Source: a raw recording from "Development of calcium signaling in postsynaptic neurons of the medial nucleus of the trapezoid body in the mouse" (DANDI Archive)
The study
The MNTB is a relay of glycinergic neurons in the auditory brainstem, each driven by a giant glutamatergic synapse, the calyx of Held. The authors imaged calcium in slices from mice aged one day to three weeks, spanning hearing onset (about day 12), while giving transmitter receptor agonists or trains of electrical stimuli.

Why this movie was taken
It is one of many recordings across ages, not chosen for what it shows. The slice is from a postnatal day 2 mouse (subject 25-029, sex unknown), with GABA and glycine applied; times, doses and order are not stored. Widefield GCaMP fluorescence brightens as calcium rises. Left: fluorescence, fixed contrast, uncorrected for bleaching. Right: dF/F against the first 40 s, roughly bleaching-corrected using the last 40 s, so slow or late changes are less certain; black -2.7%, dark grey none, white +8.2%. Paired light and dark edges suggest tissue movement, slowly darkening cells may be bleaching, and horizontal bands or uniform shifts may be optical. Motion is uncorrected. Clip 0 to 594.8 s, 100 frames about 6 s apart (every second raw frame), pixels binned 4x4; scale not recorded.

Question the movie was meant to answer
Does calcium in the MNTB change when GABA and glycine are applied at this age, and if so, where, when and in which direction?

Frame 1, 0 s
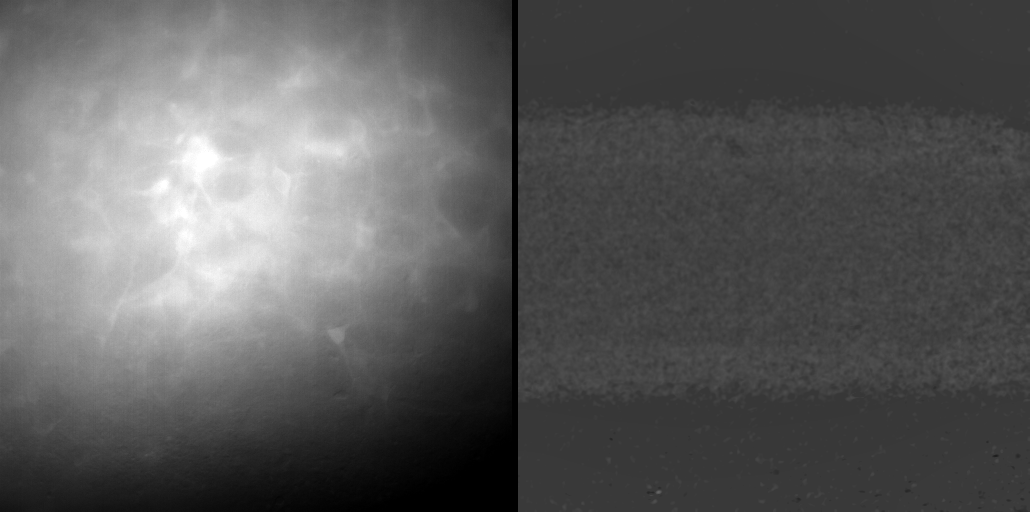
The MNTB neurons in this postnatal day 2 slice are at rest, with no cell departing from its baseline calcium. In the mature circuit, each neuron is a glycinergic relay: a calyx of Held releases glutamate, the neuron fires with precise timing, and its axon inhibits other auditory nuclei. At this age, ten days before hearing onset, calyces are only beginning to form.

The experiment probes the neurons' own GABA-A and glycine receptors, which are chloride channels. In many newborn neurons, NKCC1 loads chloride while KCC2 export is weak, so opening these channels depolarizes the membrane and can admit calcium through voltage-gated channels. If chloride is already low here, the transmitters should instead hold the cell quiet, with little change or a small calcium fall.

GCaMP labels a cluster of bright cell bodies with branching processes, plus a lone soma extending a thin process below the cluster. Rounded dim areas among them are probably weakly expressing somata, or vessels. Brightness here mixes expression, depth and resting calcium, so the brightest cells are not necessarily the most active, and some may be glia. The dF/F map shows no cell-shaped signal; its broad horizontal band is probably optical.

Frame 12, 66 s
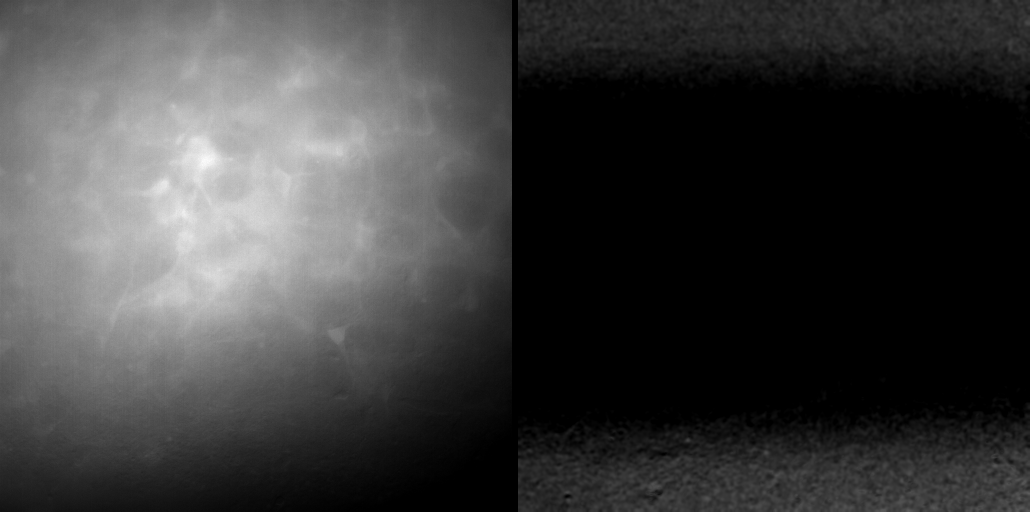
The MNTB neurons show no calcium response that can be told apart from optical change, so this interval does not yet reveal whether GABA and glycine excite or quiet them. Fluorescence steps down around 36 s and again by 66 s, but somata, processes and the haze between them dim together in a straight-edged band across the field. At the first step the dF/F map brightens above and below while darkening in between. Chloride-channel opening would act cell by cell, following GCaMP-expressing somata, so an illumination or detection change is more likely.

The lone soma and the branching process below the cluster gain paired light and dark edges from about 24 to 54 s, as expected if the slice shifts slightly, perhaps as bath flow changes. No soma brightens against its neighbours in the raw image. By 66 s the central map is at its floor, so a small calcium fall or weak rise there could be hidden.

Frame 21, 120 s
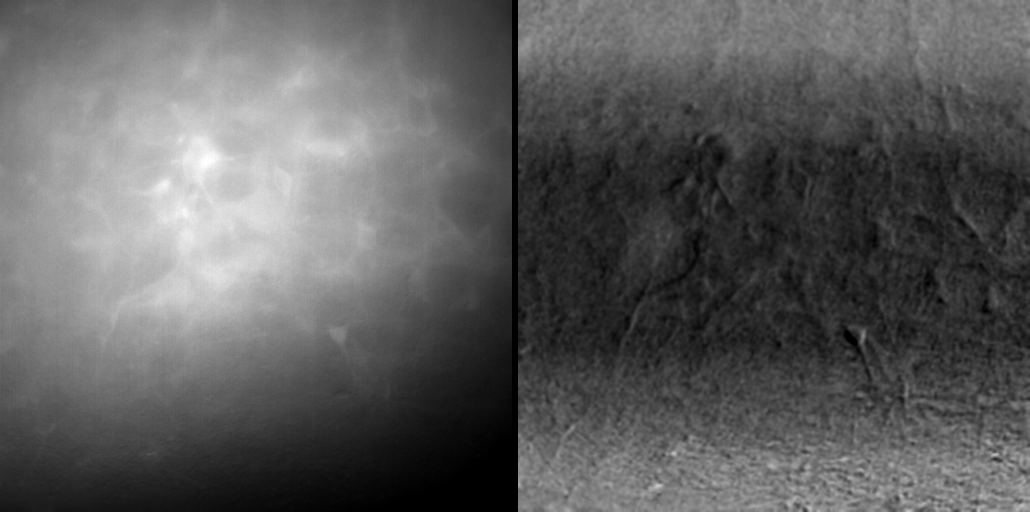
One deep or out-of-focus cell beside the labelled cluster may be raising its calcium, but the MNTB neurons as a group still show no clear response. From 96 s a soft, rounded patch stands above its surroundings, just left of the cluster's lower end, and it persists through 120 s. It lacks the paired edges of a shifted structure, and its blur would fit a soma below the focal plane. If real, it could be chloride leaving through GABA-A or glycine receptors and depolarizing an immature neuron, but a focus change or uneven bleaching could also produce it. Its onset is unknown, because the map was at its floor before then.

The general brightening is probably optical recovery, since the whole central band lifts together. As it clears, the lone soma, its process and the long process below the cluster show paired light and dark edges, so the slice has moved. No sharply focused soma fills in evenly.

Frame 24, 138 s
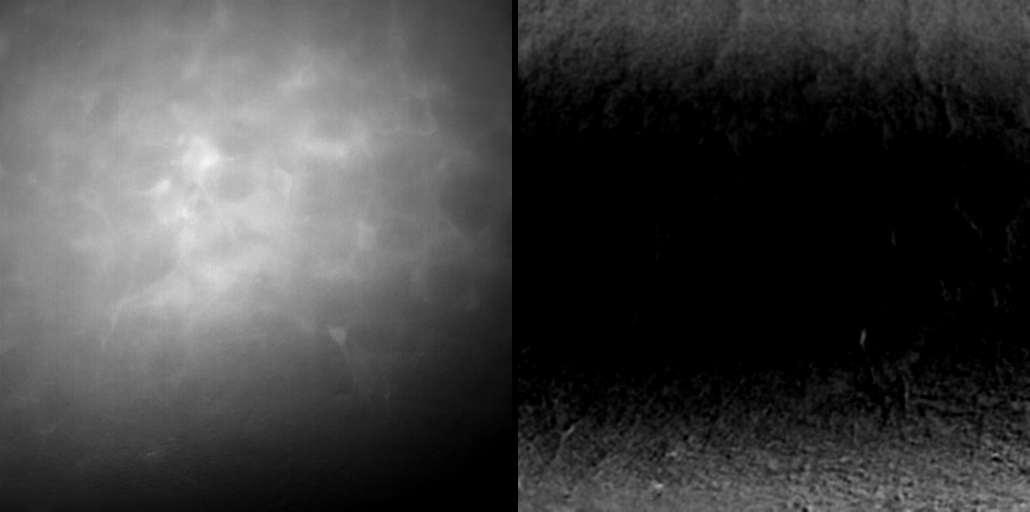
The MNTB neurons still show no calcium change that can be separated from fluctuating light, and the one candidate cell neither builds nor clearly fades while it can be seen. The soft patch beside the lower cluster stands above its surroundings through 132 s, so it has lasted at least 36 s. A slow rise during maintained depolarization could do this, but so could a fixed offset from refocusing or uneven bleaching, and the lack of any distinct rise or decay gives no support for a transient response.

By 138 s the central map is at its floor and the patch is hidden. The cells have probably not lost calcium together: somata, processes and background dim as one band after brightening briefly at 126 s, so the "recovery" noted earlier was only part of this fluctuation. The lone soma keeps its shape and contrast, and only a bright edge remains in the map, which fits the slice shift rather than calcium filling the cell.

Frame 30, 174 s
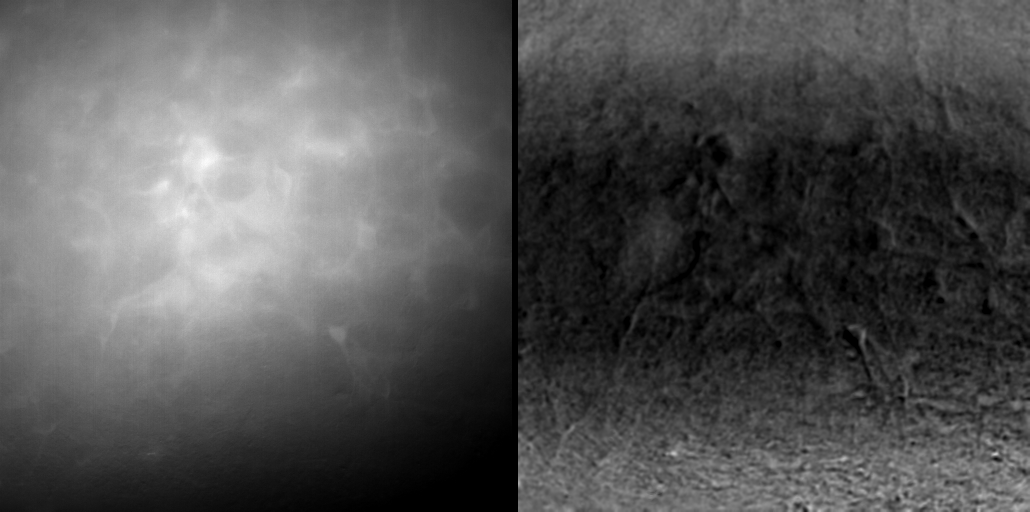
The candidate cell beside the lower cluster keeps the same modest offset, while the MNTB neurons as a group still show no calcium response. When the map lifts off its floor at 156 s, the patch is back in its old place and stays through 174 s, at least 78 s after it was first seen. At 168 s the band pattern reverses, with the centre brighter than the tissue above and below, yet the patch still stands out, so flickering light alone does not create it.

A plateau could mean sustained calcium entry in a depolarized immature neuron, but a lasting focus change now looks at least as likely. A dark line borders the patch's lower side, next to the bright-edged process, and the lone soma and its process keep their paired edges, so the slice remains displaced. The dark spot at the brightest soma in the upper cluster also has a bright rim, so displacement or bleaching explains it more readily than inhibition lowering calcium.

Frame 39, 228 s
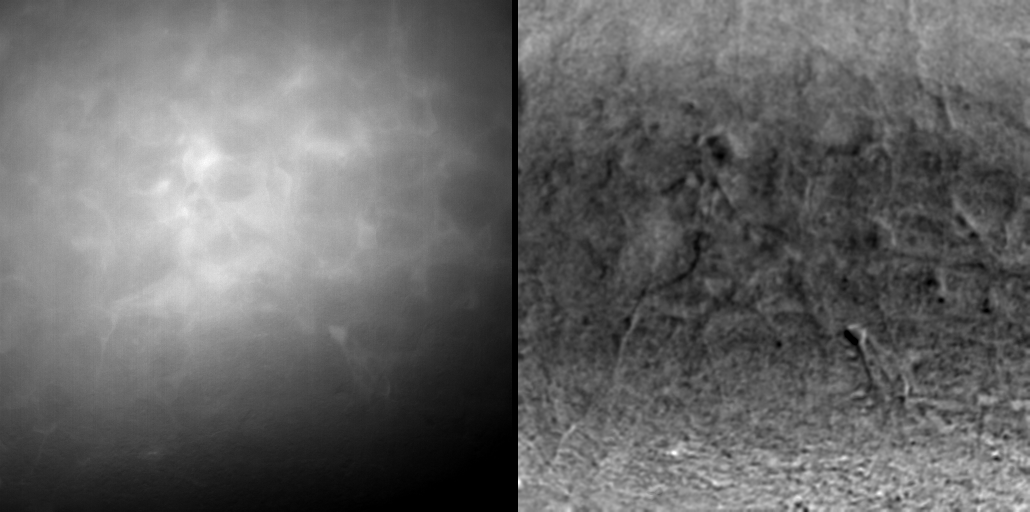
The MNTB neurons still show no calcium response, and the candidate cell beside the lower cluster looks less like a responding neuron. Its soft patch holds a similar offset through 228 s, at least 132 s after it was first seen, with no clear rise, peak or decay. It also survives a brief band reversal at 210 s, when tissue above and below darkens and then recovers by 216 s. Sustained depolarization through GABA-A or glycine receptors could still hold calcium up, but nothing in its time course points to drug arrival or washout.

A second faint, rounded lighter area lies to the right of the upper cluster, where the raw image shows a dim, cell-sized gap beside bright tissue. With the brightest soma staying dark in its core, this would fit a small focus change spreading light from bright cells into dim neighbours. The lone soma and its process keep strong paired edges, so displacement persists. Inhibition that leaves calcium unchanged remains possible, but without the application time this steadiness cannot demonstrate it.

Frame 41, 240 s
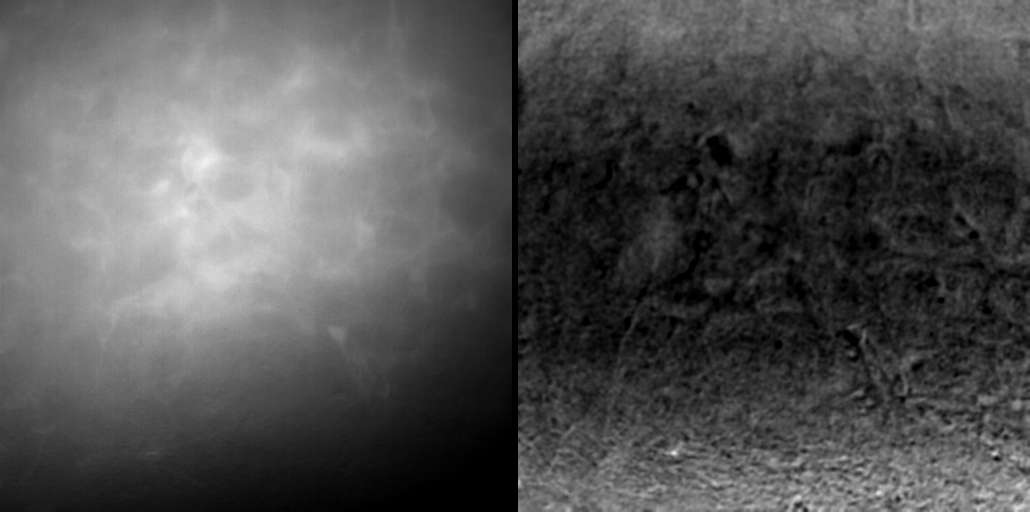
The MNTB neurons still show no calcium change that tracks individual cells. The central tissue dims progressively from 228 to 240 s, with somata, processes and the haze between them falling together, while tissue above and below dims less. Chloride-channel inhibition could lower resting calcium in many neurons, but a fall shared with the out-of-focus haze and shaped as a band fits the recurring optical fluctuation better. Parts of the centre are again near the map's floor, so a small inhibitory decrease could be hidden there.

The candidate cell beside the lower cluster keeps its offset as its surroundings darken, now at least 144 s after it was first seen. The edges along the lone soma and the long process soften by 240 s, probably because the slice has partly shifted back, yet the patch does not shrink with them. That slightly weakens sideways movement as its cause, but leaves a lasting focus change, uneven bleaching or sustained calcium entry unresolved.

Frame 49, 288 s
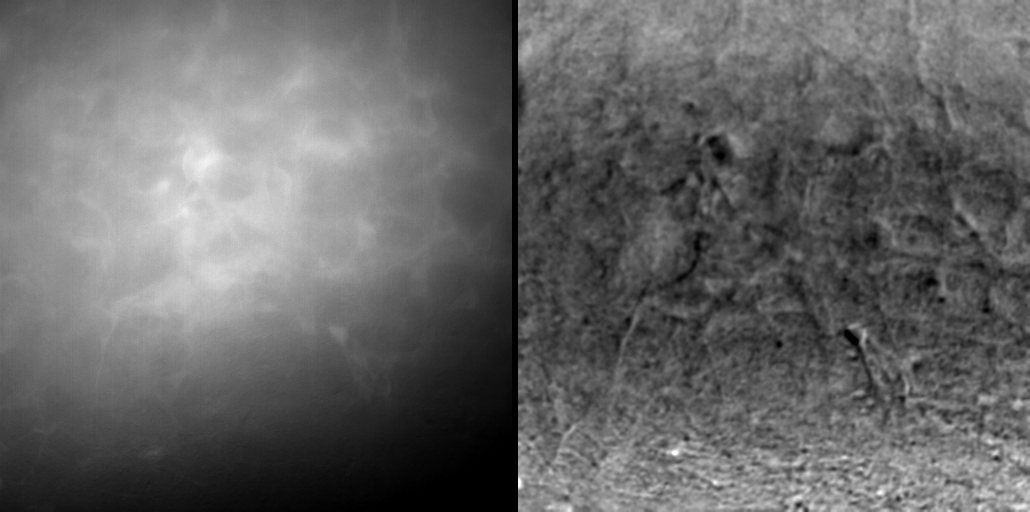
The MNTB neurons still show no cell-by-cell calcium response, and the central tissue's dimming at 240 s reverses without any soma standing out. Somata, processes and haze brighten together through 288 s, so the dimming was probably optical rather than a lasting inhibitory fall in calcium. A brief band reversal at 282 s, gone by 288 s, shows the light is still fluctuating. With the centre now well above the map's floor, a cell-specific fall of even about one percent should be easier to see, yet none appears.

The candidate cell keeps its place and a similar offset, at least 192 s after it was first seen, with no rise or decay. The line beside it, apparently continuous with the long process, is dark along its upper bend and light lower down, which fits displacement better than calcium changing in one process. Edges on the lone soma sharpen again, so the apparent return at 240 s did not last. The lighter area right of the upper cluster becomes clearer, but the renewed movement makes refocusing more likely than depolarization.

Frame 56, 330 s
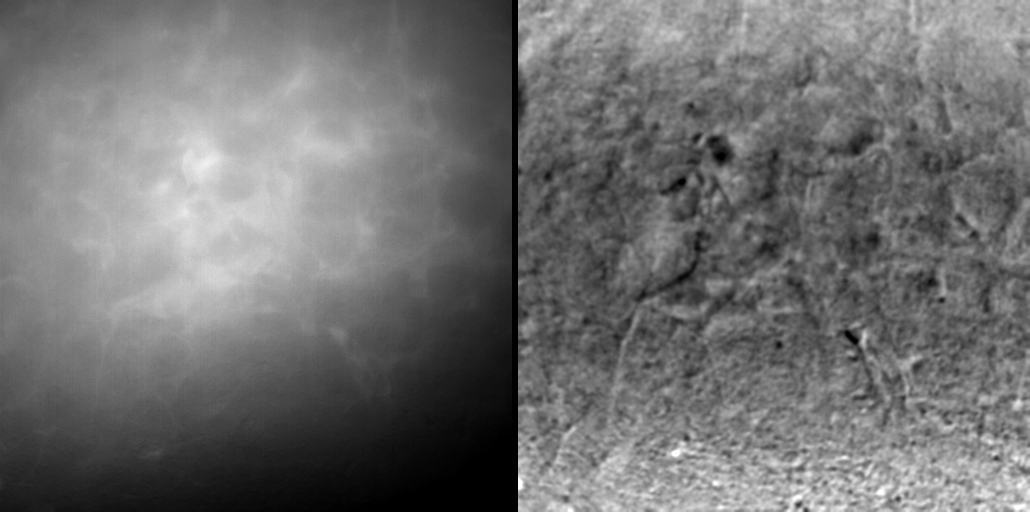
The MNTB neurons still give no calcium response that can be assigned to individual cells, though the slice probably moves or refocuses again near 324 s. The central tissue darkens from 312 to 324 s and lifts by 330 s, with somata and haze changing together, so this is more flicker than calcium.

A few spots change relative to their neighbours. A small bright soma left of the upper cluster darkens, and so does a crescent under the lighter area to the cluster's right; both stay dark at 330 s when the field brightens. Chloride-channel inhibition could lower calcium in single cells, but the bright rim beside the brightest soma fades over the same frames and the lone soma looks softer in the raw image. A focus or position change that blurs bright structures explains all of this more simply.

The candidate cell keeps its offset, now at least 234 s after it was first seen, without the decay expected of a transient response.

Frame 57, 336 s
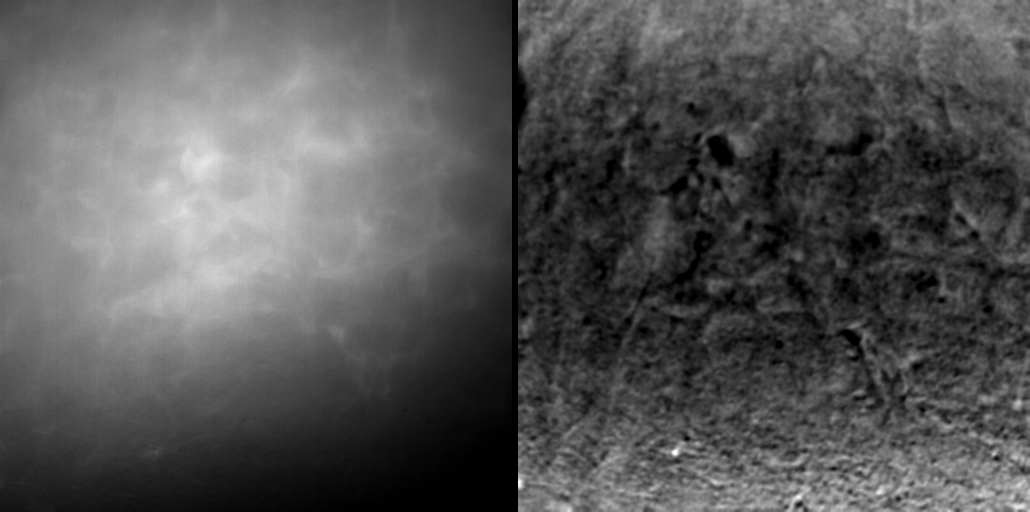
The MNTB neurons still show no calcium response of their own, and the candidate cell beside the lower cluster now looks more like a product of slice movement or refocusing. Its light patch narrows and loses its broad rounded outline between 330 and 336 s, while the dark line along its lower edge thickens. Over the same 6 s, the upper part of the long process goes from light to a dark line with a light flank, and the lone soma's dark area widens as its bright rim weakens. Calcium leaving one neuron would not reshape all of these together, but a small shift would. This weakens the point made at 240 s that the patch is independent of movement, though some sustained calcium entry cannot be excluded.

The central tissue dims again as a band, haze included, so this is probably flicker rather than GABA or glycine lowering calcium. Parts of it are close to the map's floor, where a small inhibitory fall would be hard to see.

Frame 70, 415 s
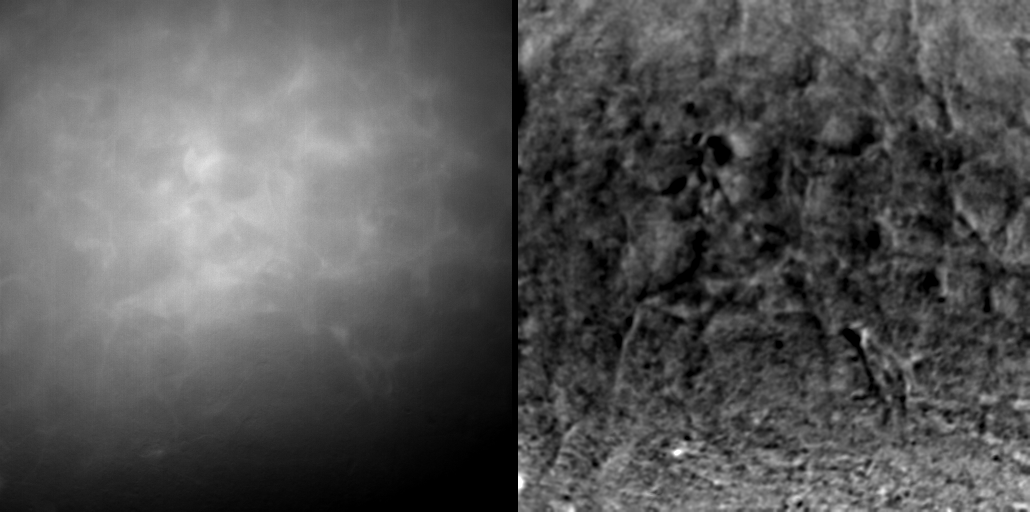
The MNTB neurons still show no calcium rise or fall that can be separated from slice movement, even where one cell-sized area now looks brighter. The rounded area right of the upper cluster is faint through 373 s and stands out from 391 to 415 s, which could be a weakly labelled neuron depolarizing through GABA-A or glycine receptors. However, a dark crescent borders its lower right side, and the lone soma's paired edges strengthen over the same frames. One small rightward shift would explain both, since a dim gap moving through bright haze should gain light on its left and lose it on its right, while a bright soma does the opposite.

The candidate cell beside the lower cluster regains a broader outline by 391 to 403 s, then weakens at 415 s as the long process's edges sharpen, again fitting displacement. Central somata and haze dim together to 373 s and recover by 403 s, so this is probably flicker rather than inhibition, although a small fall near the map's floor could be missed.

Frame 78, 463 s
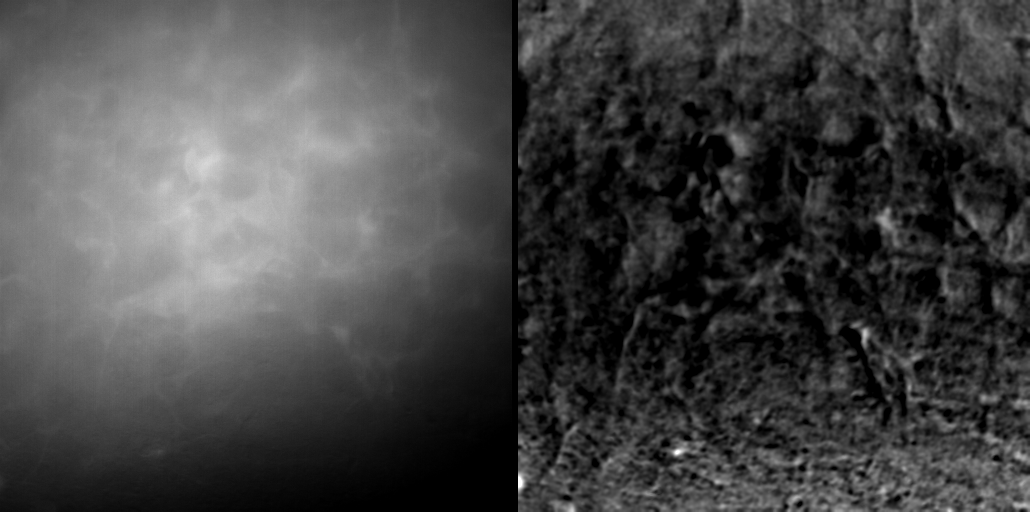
One small soma to the right of the labelled cluster very probably raises its calcium, the first change in this recording that belongs to a single cell. It already stands a little above the surrounding haze through 445 s, then brightens within about 6 s at 457 s and stays bright at 463 s, gaining a little over 2% of the local light while the tissue around it dims. Because most of that light is haze, the cell's own signal probably rises by roughly a quarter. The surrounding structures barely move or change sharpness over these frames, so displacement or refocusing explains it poorly.

Calcium entry during GABA-A or glycine receptor depolarization could produce this, but bath-applied transmitter would be expected to reach many neurons, and its neighbours do not join in. Spontaneous activity, or calcium release in a glial cell, is therefore at least as plausible.

The earlier soft patch and the rounded area right of the upper cluster show no new rise. The wider dimming by 463 s includes the haze, so it is probably flicker; with parts of the centre at the map's floor, a small inhibitory calcium fall could be hidden there.

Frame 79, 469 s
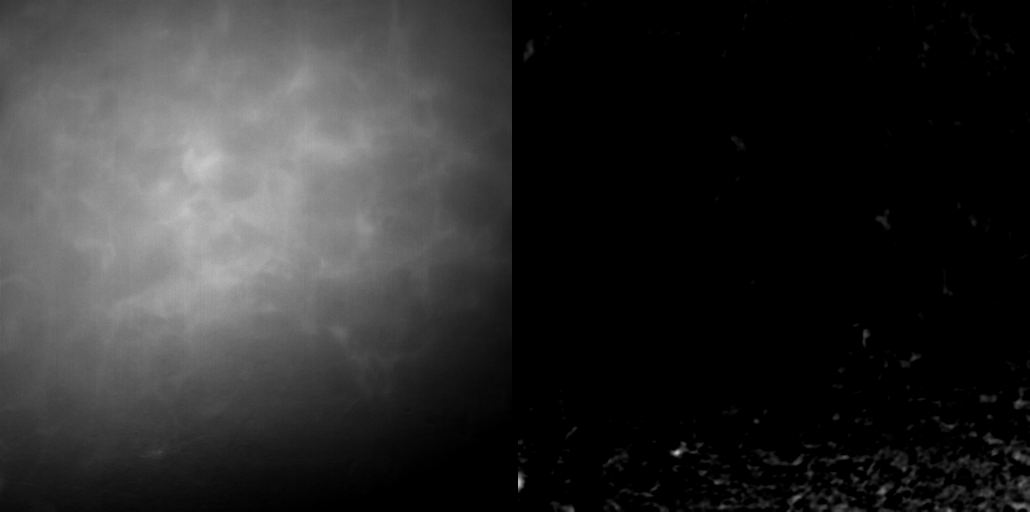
The MNTB neurons probably have not lost calcium together here, although nearly the whole dF/F map falls to its floor within 6 s. Somata, processes, haze and the tissue above the cluster all lose about 5% of their light at once, while raw fluorescence keeps the same cells and contrasts. Opening GABA-A or glycine receptors could lower calcium in many neurons, but should follow the labelled cells. A drop in light fits better, with the darkest tissue at the bottom falling less, perhaps because camera offset makes up more of its signal. At the floor of the map, a small cell-specific inhibitory fall is hidden.

The small soma right of the cluster still stands above its neighbours, but it has already lost about two fifths of its extra brightness. The slice also shifts slightly, so part of that drop could be displacement, yet the simpler reading is that the cell has begun to clear its calcium after a brief rise.

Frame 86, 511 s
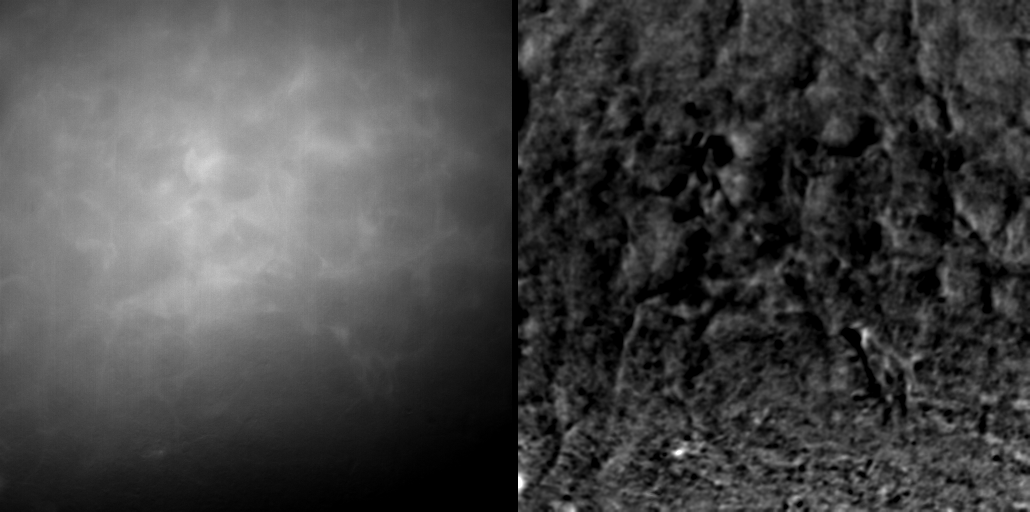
The small soma right of the labelled cluster loses its extra calcium, so its rise was a brief, single-cell event rather than a sustained drug response. It still stands out at 475 s with about half its extra brightness, and is back near its earlier level by 493 to 499 s, roughly 40 s after it rose. The slice's next clear shift comes only at 505 s, after the decay, and nearby structures keep their sharpness, so movement or refocusing does not readily explain the fading. A fast rise and a decay over tens of seconds would suit spontaneous neuronal activity or glial calcium release, and no neighbours join in as shared GABA-A or glycine receptor depolarization would predict.

The other MNTB neurons show no group response. The whole-field fall lifts only partly by 481 s, when about half the centre is still at the map's floor, deepens again at 493 s with the tissue above the cluster darkest, then lifts by 511 s, haze included, supporting changing light over inhibition. At 511 s the remaining dark cores and crescents have light flanks, fitting displacement.

